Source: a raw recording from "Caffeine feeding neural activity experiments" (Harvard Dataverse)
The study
Five starved, tethered female Drosophila were imaged in 4-min trials before, during and after drinking sucrose alone (one fly) or sucrose with 8 or 40 mg/ml caffeine (four flies), to follow neural activity around feeding. Trials of one fly are repeated measures.

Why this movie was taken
It is a post-feeding trial of the sucrose-only control, starved 21-23 h, on an air-supported ball, starting 30.6 min after the start of the trial in which 8 mg/ml sucrose was offered. No feeding stimulus is described for this trial. All neurons express GCaMP6f (calcium) and tdTomato (anatomy). Top left: two-photon cross-section of the cervical connective, dorsal up (inferred), GCaMP green, tdTomato magenta, not motion-corrected; axons appear as ellipses, with paired giant fibres at the dorsal midline. Top right: motion-corrected GCaMP dF/F (black 0 or less, blue 40%, red 100%, orange 200%, yellow 300%, white 400% or more); F0 is this trial's dim frames, and residual motion can mimic signal, mainly at edges. Bottom: side camera, head right, averaged over the same bins, so steps are not resolved. 243 frames, 0.986 s each, 0-239.5 s; each averages 16 scans. 0.48 µm/px across.

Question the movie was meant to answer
Does calcium activity in the connective change over this trial, where and when, and how does it relate to the fly's behaviour?

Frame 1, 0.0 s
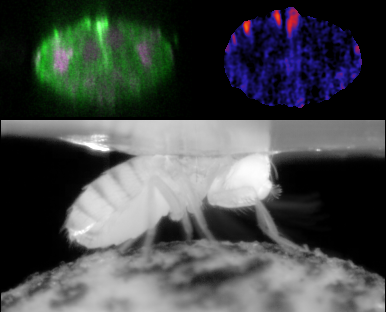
The cervical connective is the fly's neck nerve bundle. Descending axons carry the brain's commands through it to the motor circuits of the ventral nerve cord, while ascending axons return information about limb movement, touch and internal state. Spikes open voltage-gated calcium channels, so GCaMP6f reports recent firing, slowly and summed over about a second, while tdTomato marks axons whether or not they are active. This trial asks how that traffic behaves, with no food offered, about half an hour after sucrose was offered to a starved fly. Drinking could have changed hunger, locomotor drive or gut-derived signals.

Activity is already selective: a few axon groups at the dorsal midline and one dorsolateral group on one side reach roughly 100-200% dF/F, while most of the connective stays below about 40%. The thin patches at the margin could be residual motion. Two round, tdTomato-dominated profiles flanking the dorsal midline are probably the giant fibres, which drive escape take-off; they show no clear rise. The fly stands with its visible legs fairly sharp on the ball and no obvious proboscis extension, so it is probably not walking vigorously, although faint blur ahead of the head may be a moving foreleg. What the active dorsal axons encode cannot be told from one frame.

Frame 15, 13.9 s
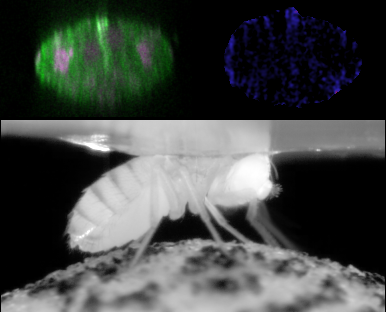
The fly alternates walking bouts with pauses, and different axon groups become active with each. At 2.0, 4.9 and 11.9 s the legs and ball blur, so the fly is walking; dorsolateral and ventrolateral groups on both sides then reach about 100% dF/F. They probably carry descending locomotor drive, ascending reports of leg movement, or both; in other flies, descending axons tuned to walking lie throughout the dorsal connective (PMC9605690). Walking also moves the connective most, but the patches recur at the same sites and extend inward from the rim, which favours real calcium signals.

As the ball nearly stops at 7.9 s, the lateral groups fade while two neighbouring foci on one side of the dorsal midline rise to about 90%. They reach about 150% at 8.9 s, when a foreleg sweeps ahead of the head and the ball is turning again. This is not the 0.0 s pattern, which included the main midline axons, now low. Similar sweeps at 4.9 and 11.9 s come with much weaker midline activity, so this pair does not simply follow foreleg movement.

By 13.9 s the fly stands almost still and the connective falls close to baseline. The main midline axons still look bright in raw GCaMP, but their dF/F is low, so that brightness is mostly resting fluorescence. The probable giant fibres show no clear rise.

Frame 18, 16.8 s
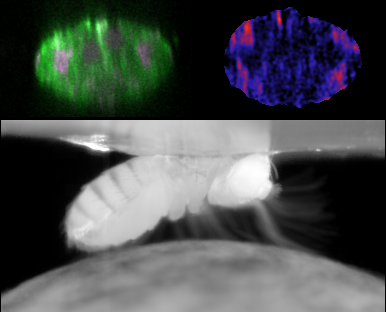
The fly starts walking again, and its connective axons switch on in sequence. At 14.8 s the legs and ball blur. Two small dorsal foci on one side, one dorsolateral and one just beside the midline, rise to about 100% dF/F or more while the lateral groups stay low. The connective shifts at this onset, but both foci persist as it sharpens, so they are probably real calcium signals.

By 16.8 s, with the ball still turning, dorsolateral and ventrolateral groups on both sides approach 100%. The early foci may carry a command to start or steer, and the lateral groups sustained drive or leg feedback. GCaMP6f's summed, second-scale signal cannot prove that order, and the ball's turning direction is unreadable.

The forelegs sweep widely ahead of the head. Of the two midline foci active at 8.9 s, one is the focus active here, but its neighbour stays low, so the two can be recruited separately and neither simply follows foreleg sweeps. The probable giant fibres remain quiet, so this looks like walking without an escape command.

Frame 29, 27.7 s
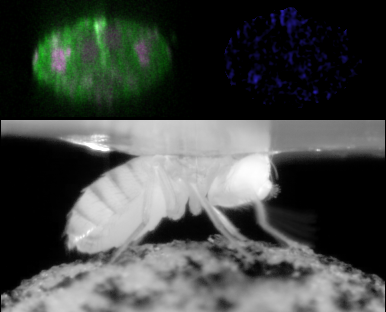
The walking bout builds, then ends, and the connective follows it up and back to baseline. From 16.8 to 20.8 s the legs and ball stay blurred while the dorsolateral and ventrolateral groups strengthen, the dorsolateral group on one side reaching about 200% dF/F. The focus beside the midline stays active too, which weakens my idea that the early foci carry only a start command.

The groups do not switch off together. At 23.8 s the ball still turns, but the midline focus has gone and the ventrolateral groups have faded, while the stronger dorsolateral group persists. By 25.7 s the middle leg is planted and that group is fading, although blur from connective movement makes this value uncertain. By 27.7 s the connective is almost silent.

GCaMP6f usually decays in under a second, so the spread probably reflects falling firing rather than dye lag alone. A foreleg still sweeps at 25.7 s, and faintly at 27.7 s, with little activity, so this movement alone does not recruit the walking groups strongly.

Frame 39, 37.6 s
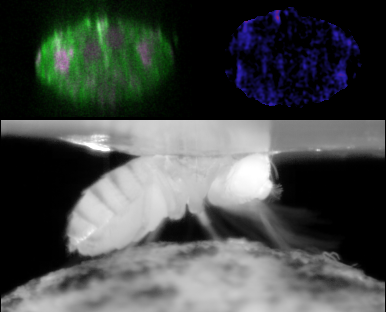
The fly rests for several seconds, sweeps its forelegs and then moves the ball briefly without sustained walking, and the connective responds only weakly. At 29.7 s the legs are sharply planted and the axons are near baseline apart from small lateral-rim patches, which could be residual motion. At 32.7 s the forelegs sweep widely over a still ball, yet no axon group clearly rises, further separating foreleg movement from the walking groups and from the midline pair active at 8.9 s. A brief ball movement at 34.6 s also leaves almost no signal, perhaps because it recruits too few spikes.

At 36.6 s the legs and ball blur strongly, but by 37.6 s the movement is already easing. The focus beside the dorsal midline reaches only about 60% dF/F, and the dorsolateral and ventrolateral groups about 40%, well below the start at 14.8 s. The midline focus is again the strongest site, which is weak support for its early recruitment in movement. The faint, diffuse rise could partly be motion.

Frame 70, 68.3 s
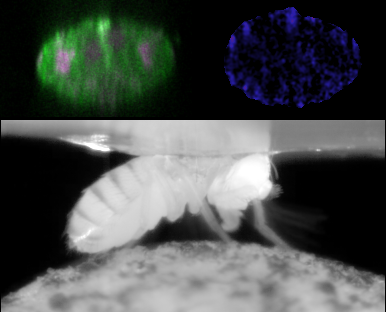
The fly repeatedly stops and walks, and its sharpest midline burst comes while it stands. At 44.4 s, on a still ball with the middle and hind legs planted, two neighbouring foci on one side of the dorsal midline jump from about 20% to roughly 130-180% dF/F while the rest of the connective is silent. They halve within a second and nearly fade by 46.3 s. They also brighten in raw GCaMP without connective displacement, so this is almost certainly real firing. The same pair rose at 7.9-8.9 s. The forelegs are being drawn in and settled, and the proboscis is out by 46.3 s, but sweeps at 42.6 and 58.4 s bring near-silence, so the burst's meaning is unknown.

Vigorous walking then recruits different combinations of axons. At 47.5 s activity is mostly confined to the focus beside the midline and a dorsolateral focus on the same side; by 49.5 s the midline focus exceeds 200% and the lateral groups are rising. At 53.4 s that focus is low while the dorsolateral one reaches about 100%. By 63.3 s both foci are strong, with weaker lateral activity on both sides. Walking alone therefore does not fix the pattern; speed, steering or bout phase may, but ball direction is unreadable.

By 68.3 s the legs are mostly planted with the proboscis extended below the head, and only weak signal, mainly in the main midline axons and near the rim, remains.

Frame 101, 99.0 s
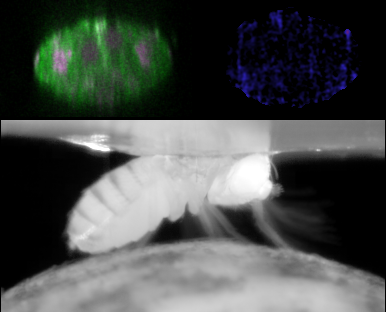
The fly walks, stands, walks again and rests, and its axons keep firing briefly after one bout and build gradually in the next. By 73.2 s a vigorous bout is ending: the legs settle on a slightly blurred ball, yet the focus beside the midline still exceeds 150% dF/F, with two dorsolateral foci on the same side at about 90-140% and a weaker rim signal opposite. A second earlier, groups on both sides were active in vigorous walking, so this is probably trailing activity. From 75.2 to 77.2 s the legs are planted, the proboscis is extended below the head and the connective is almost silent.

At 78.2 s walking restarts with heavy blur. One dorsolateral focus reaches about 100% and the midline focus about 70%, while the ventrolateral groups stay below 50%; two seconds later the dorsolateral group exceeds 200% and the ventrolateral groups about 100%. This build-up fits drive or leg feedback that accumulates during walking.

At 83.1 s a foreleg is probably held out ahead of the head, with only weak, diffuse signal. By 89.1 s the fly is motionless with the proboscis out and its axons almost silent.

After brief movements at 92.1 and 94.0 s, the fly mostly stands with its forelegs waving until 98.0 s. The strongest focus is now dorsolateral on the opposite side and fades over this period. The ball hardly turns, so steering is an unlikely cause, and the large connective displacement makes motion at the rim a serious alternative. By 99.0 s the legs and ball move again with little signal.

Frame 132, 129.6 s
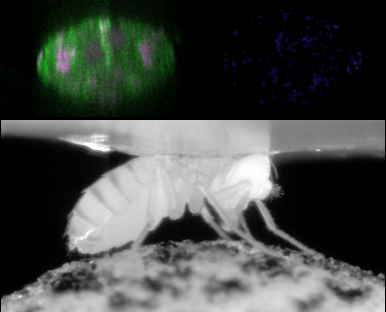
The fly makes repeated walking bouts, then stops completely, and in each of three starts the midline focus brightens strongly before the lateral groups reach their peak. At 100.0 s, a second after movement began, the focus beside the dorsal midline reaches about 150% dF/F while the lateral groups are near 75%; by 102.9 s they are strong too. The fly plants its legs at 105.9 s with the proboscis out, and the connective falls almost silent.

The order then repeats. At 107.9 s the focus is near 160% and the dorsolateral group near 50%, rising to about 190% a second later alongside a fainter pair near the connective's centre. After another stop at 112.8 s, the focus reaches about 125% at 114.8 s and the dorsolateral group over 200% at 116.8 s. Slow ball movement precedes the focus by about a second at 99.0, 106.9 and 113.8 s, so it seems to accompany the acceleration into vigorous walking rather than the first movement. Connective motion could contribute at these onsets, and one-second averaging blurs the order.

At 119.8 s wide foreleg sweeps bring only weak lateral activity. By 124.7 s the dorsolateral and ventrolateral groups are again near 100% with the midline focus low, so lateral activity can recur without it.

By 129.6 s every visible leg is planted and the connective is almost silent: nothing suggests a lasting rise through this stretch.

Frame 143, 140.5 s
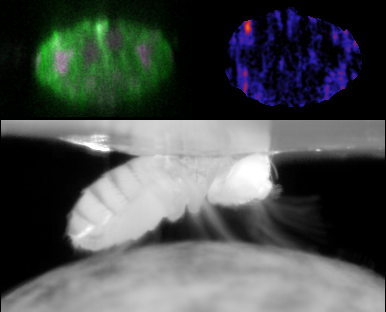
The fly makes a short movement, rests, then starts a more vigorous bout, and its axons respond much more strongly to the second. At 131.6 s the legs and ball blur heavily for about a second, yet the lateral groups on both sides reach only about 40-50% dF/F, another sign that movement vigour alone does not set the signal; so brief a movement may also leave little time for calcium to build up.

The proboscis is extended below the head through this movement and at the pause after it. By 136.6 s the legs are planted, the connective is nearly silent and the proboscis, blurred by its own movement, reaches down toward the ball. Silence would make sense, because proboscis motor neurons lie in the subesophageal zone of the brain and leave by the labial and pharyngeal nerves (PMC5315463), so extension need not send commands down the neck.

At 138.6 s movement resumes with only a small dorsal-midline spot. By 140.5 s one dorsolateral focus exceeds 100%, with weaker ventrolateral activity on both sides. That focus also brightens in raw GCaMP, favouring real calcium. The probable giant fibres stay quiet.

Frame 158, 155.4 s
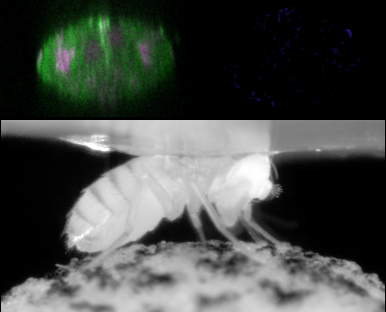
The fly's walking outlasts its strong axonal signal, then gives way to foreleg movement, brief shifts of the ball and rest. At 142.5 s the legs and ball still blur heavily, but the dorsolateral focus has gone and the connective is mostly below 40% dF/F. After a near-stop, movement resumes at 145.5 s with still weaker signal. The strong firing was probably transient within the bout, not sustained throughout it.

At 148.5 s the middle and hind legs are planted while the forelegs sweep ahead of the head, possibly in grooming or reaching. Small dorsal and lateral spots appear, but the connective has shifted, so motion may explain them. Brief ball movements at 151.4 and 152.4 s come with little signal beyond a small midline spot, as at 34.6 s. By 155.4 s the fly stands and the connective is almost silent, again at baseline.

A blunt, partly blurred structure below the head at 155.4 s hangs behind the folded foreleg, much like the extended proboscis at 136.6 s. Extension again comes with near-silence, though the overlap of leg and mouthparts makes this example less certain.

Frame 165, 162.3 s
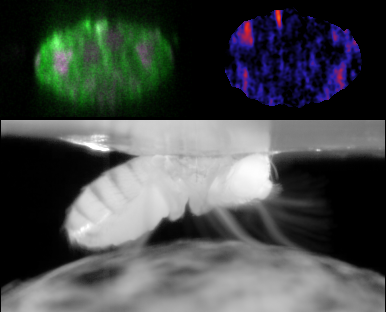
The fly makes a brief movement, pauses, then begins a walking bout that recruits its connective axons in stages. At 156.4 s the ball blurs, but only weak diffuse signal and a small spot beside the dorsal midline appear. At 157.4 and 158.3 s the middle leg is planted while the forelegs sweep, and the connective is almost silent, so foreleg movement again fails to recruit the walking groups.

By 160.3 s the ball is turning and the focus beside the midline exceeds 100% dF/F, ahead of strong lateral signal. It halves at 161.3 s, although the ball blurs about as much, then returns at 162.3 s with a dorsolateral group on the same side and ventrolateral groups on both sides. The midline and dorsolateral foci also brighten in raw GCaMP, favouring real calcium.

The midline axons are again recruited early, but their dip and return within the bout suggest phasic drive, perhaps for accelerating or steering. By 162.3 s midline and lateral groups fire together, so they can serve the same walking state.

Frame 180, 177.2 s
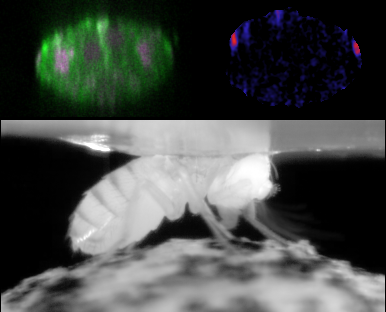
The fly walks, slows, walks vigorously again and then plants its legs, and separate axon groups follow different phases. At 164.3 s, with the ball heavily blurred, the focus beside the dorsal midline stays strong while the lateral groups fade; by 167.3 s, as the ball sharpens, this reverses. A second later, in renewed vigorous walking, both are strong together. The fly plants its legs at 171.2 s, and the connective stays nearly silent through the first movement at 172.2 s; both sets return at 174.2 s. This fits phasic midline drive during vigorous walking.

At 177.2 s the walking groups are low, yet paired dorsolateral rim foci remain near 100%. Both were brighter in the previous seconds of walking, so they are probably trailing activity, although posture, limb or internal-state signals and rim motion remain possible. They also brighten in raw GCaMP, favouring real calcium.

A tapered structure below the head, distinct from the forelegs at 170.2, 172.2 and 177.2 s, is probably an extended proboscis. The rim foci are absent at 172.2 s, so they do not simply track extension.

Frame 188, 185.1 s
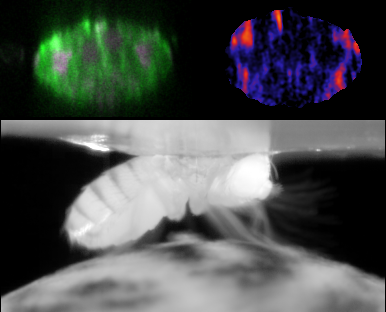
The fly rests for a few seconds, then starts a walking bout in which its connective axons come on together and build up, rather than in sequence. At 178.1 and 180.1 s the legs are planted on a still ball and the connective is almost silent, although the probable proboscis is still visible below the head. The rim foci of 177.2 s have faded while this stance is held, so my suggestion that they signal posture is weakened.

At 181.1 s legs and ball already blur, yet only a small rim spot appears. By 182.1 s the focus beside the midline and the lateral groups on both sides all rise, strengthening by 184.1 s. This argues against the midline axons always leading the bout, though one-second averaging could hide a short lead.

At 185.1 s the ball blurs less, but the midline focus and one dorsolateral group approach 200%, also brightening in raw GCaMP. Firing probably keeps building as speed eases, perhaps from leg feedback or a sustained walking state. The probable giant fibres stay quiet.

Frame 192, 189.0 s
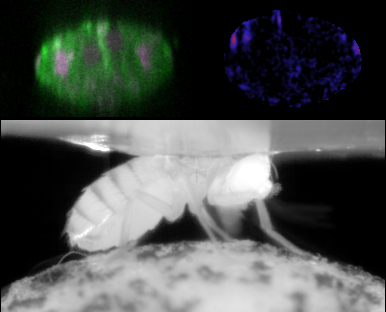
The fly sustains its walking bout and then stops, and the connective axons stay strongly active until the stop, then fall almost silent within about a second. At 186.1 and 187.0 s the ball blurs heavily. The strongest dorsolateral group climbs above 200% dF/F, with ventrolateral groups on both sides still near 100%, so the easing at 185.1 s was brief and my link between rising firing and slowing was premature. The midline focus weakens at 187.0 s and recovers at 188.0 s as the ball slows, so it does not simply follow vigour.

By 189.0 s the visible middle leg is planted. This steep drop fits firing that ended abruptly, followed by GCaMP6f decay. Small dorsolateral rim foci linger on both sides, as at 177.2 s; both follow walking, so they are probably trailing activity or dye decay rather than a posture signal, though rim motion could contribute. The probable proboscis is visible again, blurred below the head, with little connective signal, as at earlier stops.

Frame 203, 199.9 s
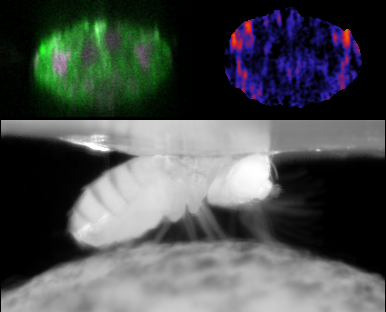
The fly starts walking again, stops briefly, then speeds up, and its lateral axons follow each phase while the midline axons join late. By 191.0 s the legs and ball blur, and the dorsolateral and ventrolateral groups on both sides reach about 100% dF/F or more, with the focus beside the midline still low. That focus lights up only at 193.0-194.0 s, as one dorsolateral group nears 200%. This order reverses 160.3 s, so my idea that midline axons lead the bout no longer holds as a rule; a phasic role within walking fits better.

At 196.0 s the ball slows and the midline focus has largely faded, while the dorsolateral groups persist, as at 23.8 s. By 197.0 s the fly has planted its legs with the proboscis out, and only rim foci remain. At 197.9 s the legs move again, yet the connective is still close to baseline, so this low signal belongs to the end of one bout and the start of the next.

Renewed vigour at 199.9 s brings back the lateral groups without strong midline firing. The dorsolateral rise also shows in raw GCaMP, but the thin lateral streaks could partly be motion.

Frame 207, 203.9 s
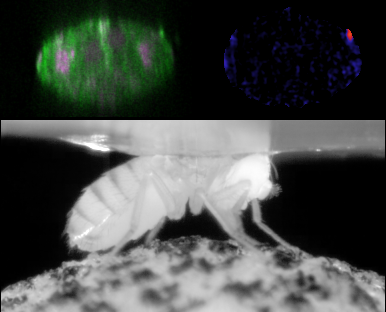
The fly ends its walking bout by planting its legs, and its connective axons fall silent in a staggered order. While legs and ball blur from 199.9 to 201.9 s, the dorsolateral and ventrolateral groups stay active on both sides, and the focus beside the midline climbs late, to nearly 200% dF/F in the last second of walking. It again joins well after the lateral groups, as in the previous bout, so it probably marks a phase within walking, perhaps steering or preparing to stop.

By 202.9 s the legs are planted. The ventrolateral groups have almost vanished, while the midline focus and dorsolateral rim foci fade more slowly. At 203.9 s only one dorsolateral rim focus remains above 100%, also bright in raw GCaMP. Persisting through a second of stillness, it may reflect trailing firing or slow calcium clearance more than fast dye decay, which my 189.0 s note left open, though an edge artefact remains possible. The probable giant fibres stay quiet.

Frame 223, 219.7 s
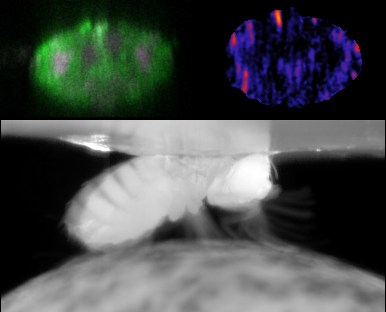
The fly makes several short movements that recruit its connective axons very unequally, then begins a walking bout that brings part of the walking pattern back. At 206.8 s the legs and ball blur heavily for about a second, yet the lateral groups stay mostly below 40% dF/F, as at 131.6 s. A similar burst at 213.8 s takes the focus beside the midline and one dorsolateral focus to about 125%; at the planted stance of 214.8 s a small dorsal-midline spot lingers. Milder movement at 211.8 s brings little signal.

The dorsolateral rim focus declines steadily while the fly stands, losing roughly half its dF/F every two seconds until 205.8 s. Its raw GCaMP falls while tdTomato there stays level, so a real, slowly ending calcium signal is likelier than an edge artefact. It flickers back with the movement at 206.8 s and at the stance of 208.8 s, and is gone by 211.8 s, so it is not one continuous persistent signal.

At 216.7 s a blunt-tipped structure below the head, probably the extended proboscis, again accompanies near-silence.

At 217.7 s the midline focus rises above 100% ahead of the lateral groups. By 219.7 s it reaches about 150-200%, with smaller lateral foci on both sides. It also brightens in raw GCaMP, favouring real calcium, but connective motion could produce many of the thin streaks.

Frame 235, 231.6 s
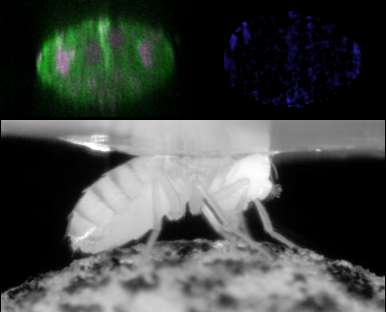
The fly sustains a walking bout that dips and recovers, then stops, and its connective axons follow this course before falling silent. By 221.7 s dorsolateral and ventrolateral groups on both sides exceed about 100% dF/F. They recur at the same sites at 227.6 and 229.6 s, with dorsolateral brightening in raw GCaMP, so my 219.7 s note gave motion too much weight for these groups.

At 223.7 s the ball slows and the lateral groups fade, while the focus beside the midline persists. At 225.6 s the ball blurs again and the dorsolateral groups return, but that focus is low, then recovers by 227.6 s. This reverses the slowing at 196.0 s, so the midline axons probably carry a phasic signal, perhaps steering, rather than speed.

By 231.6 s all visible legs are planted and activity is below about 40%, so firing probably stopped with the walk. No strong rim focus lingers, so its persistence after 203.9 s is not an obligatory part of stopping. The probable giant fibres stay quiet.

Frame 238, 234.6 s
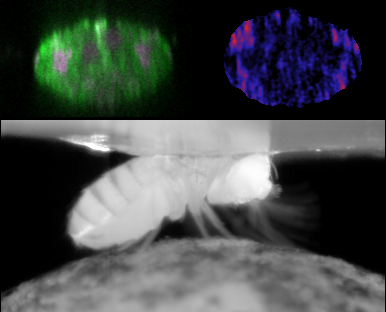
The fly stands for about a second longer, then starts walking, and most of the axonal response arrives roughly a second after vigorous movement begins. At 232.6 s the visible middle and hind legs are still planted and the connective is near baseline; the small lateral-rim patches could be residual motion.

By 233.6 s the legs and ball blur heavily, yet the lateral groups mostly stay below 40% dF/F. Only a small focus beside the dorsal midline approaches 100%, at the rim of a connective that has just shifted. At 234.6 s the ball blurs less, but dorsolateral and ventrolateral groups on both sides reach about 100%, while that focus weakens. The dorsolateral rise also shows in raw GCaMP, favouring real calcium.

This delay, as at 181.1-182.1 s, fits leg feedback or a walking-state signal that builds up better than a brief start command, although calcium accumulation and one-second averaging could hide earlier firing. The probable giant fibres stay quiet.

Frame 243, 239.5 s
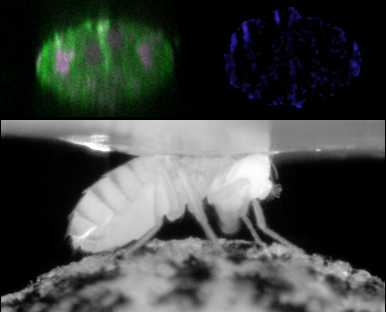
The fly finishes the trial with one more walking bout that builds and then stops, and its connective axons rise, narrow to a few groups and fall silent. At 236.5 s the ball blurs heavily and the dorsolateral groups strengthen, with ventrolateral activity on both sides. At 237.5 s one dorsolateral group exceeds 200% dF/F and the focus beside the midline peaks late, while most ventrolateral activity and the opposite side fade. The connective blurs then, so motion may inflate that peak, but the dorsolateral rise was already visible in raw GCaMP at 236.5 s.

By 238.5 s the ball slows and only dorsolateral and midline foci stand out; by 239.5 s the visible legs are planted and the connective is near baseline. The probable proboscis reappears in near-silence, although a folded foreleg lies close by.

Overall, activity was recurrent and walking-linked, with no obvious lasting rise. Without the pre-feeding trial, none of it can be attributed to drinking.

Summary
The cervical connective carries descending commands and ascending body signals between brain and ventral nerve cord; GCaMP6f reports their recent firing. About half an hour after sucrose was offered, the fly alternated walking, foreleg movements and rest, and the connective as a whole averaged roughly 20% dF/F during movement against 4% in stance. Walking recruited dorsolateral and ventrolateral groups on both sides, often with a focus beside the dorsal midline (16.8-20.8, 100-103, 162.3, 182-188, 199.9-201.9, 221.7-229.6, 234.6-237.5 s). The lateral groups usually built up over one to three seconds. The midline focus often rose strongly before they peaked (100.0, 107.9, 114.8, 160.3, 217.7 s) but could join late (193-194 s). At 44.4 s a pair of midline foci fired while the fly stood still. Some brief movements brought little signal (131.6, 206.8 s). Activity usually fell near baseline when the legs were planted (13.9, 89.1, 129.6, 155.4, 239.5 s), although rim foci could trail off over a few seconds (177.2, 202.9-205.8 s). The probable giant fibres showed no clear rise. No lasting rise or fall was obvious.

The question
Partly answered. Calcium activity changes repeatedly, mainly in dorsolateral and ventrolateral groups and a focus beside the dorsal midline. It is linked to walking: compare 162.3 and 199.9 s with the quiet stances at 89.1 and 239.5 s. Recurrence at the same sites, brightening in raw GCaMP, and the lack of any positive relation between signal and the size of connective displacement favour real signal, though motion adds uncertainty, especially at the rim. In other flies, descending axons tuned to walking likewise lie across the dorsal connective, and many report turning more than speed (PMC9605690). The link is loose: a midline burst occurred on a still ball (44.4 s), and signal was weak during brief vigorous movement (131.6, 206.8 s). The movie cannot separate command from feedback, resolve speed or steering, or attribute anything to drinking without a pre-feeding trial of this fly.

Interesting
First, the proboscis extends at most pauses from 46.3 s onward (75-77, 86-92, 105.9, 136.6, 177-180, 197.0, 216.7, 239.5 s) with a nearly silent connective and no food described, whereas it is not visibly extended in the stance at 29-31 s. Resting flies often extend the proboscis spontaneously, and some ascending neurons report trains of extensions over more than ten seconds (PMC10076225), so this need not be residual feeding drive. Confidence in the extension is high, in its cause low. A front camera and comparison with pre-feeding trials would test it.

Second, two foci beside the dorsal midline fired strongly at 44.4-45.4 s while the fly stood, as they had at 7.9-8.9 s, and one of them is the focus that comes and goes within walking bouts. The burst is almost certainly real calcium; its meaning is unknown, perhaps a discrete limb or mouthpart action. Ball tracking with faster imaging, then driver lines labelling candidate neurons, could identify it.

Third, a dorsolateral rim focus faded over about three seconds after the legs were planted at 202.9 s, then flickered with later movement. Its raw GCaMP fell while tdTomato stayed level, which favours slowly ending firing or slow calcium clearance over an edge artefact; confidence is moderate. A calcium-insensitive control and repeated stops would test this.

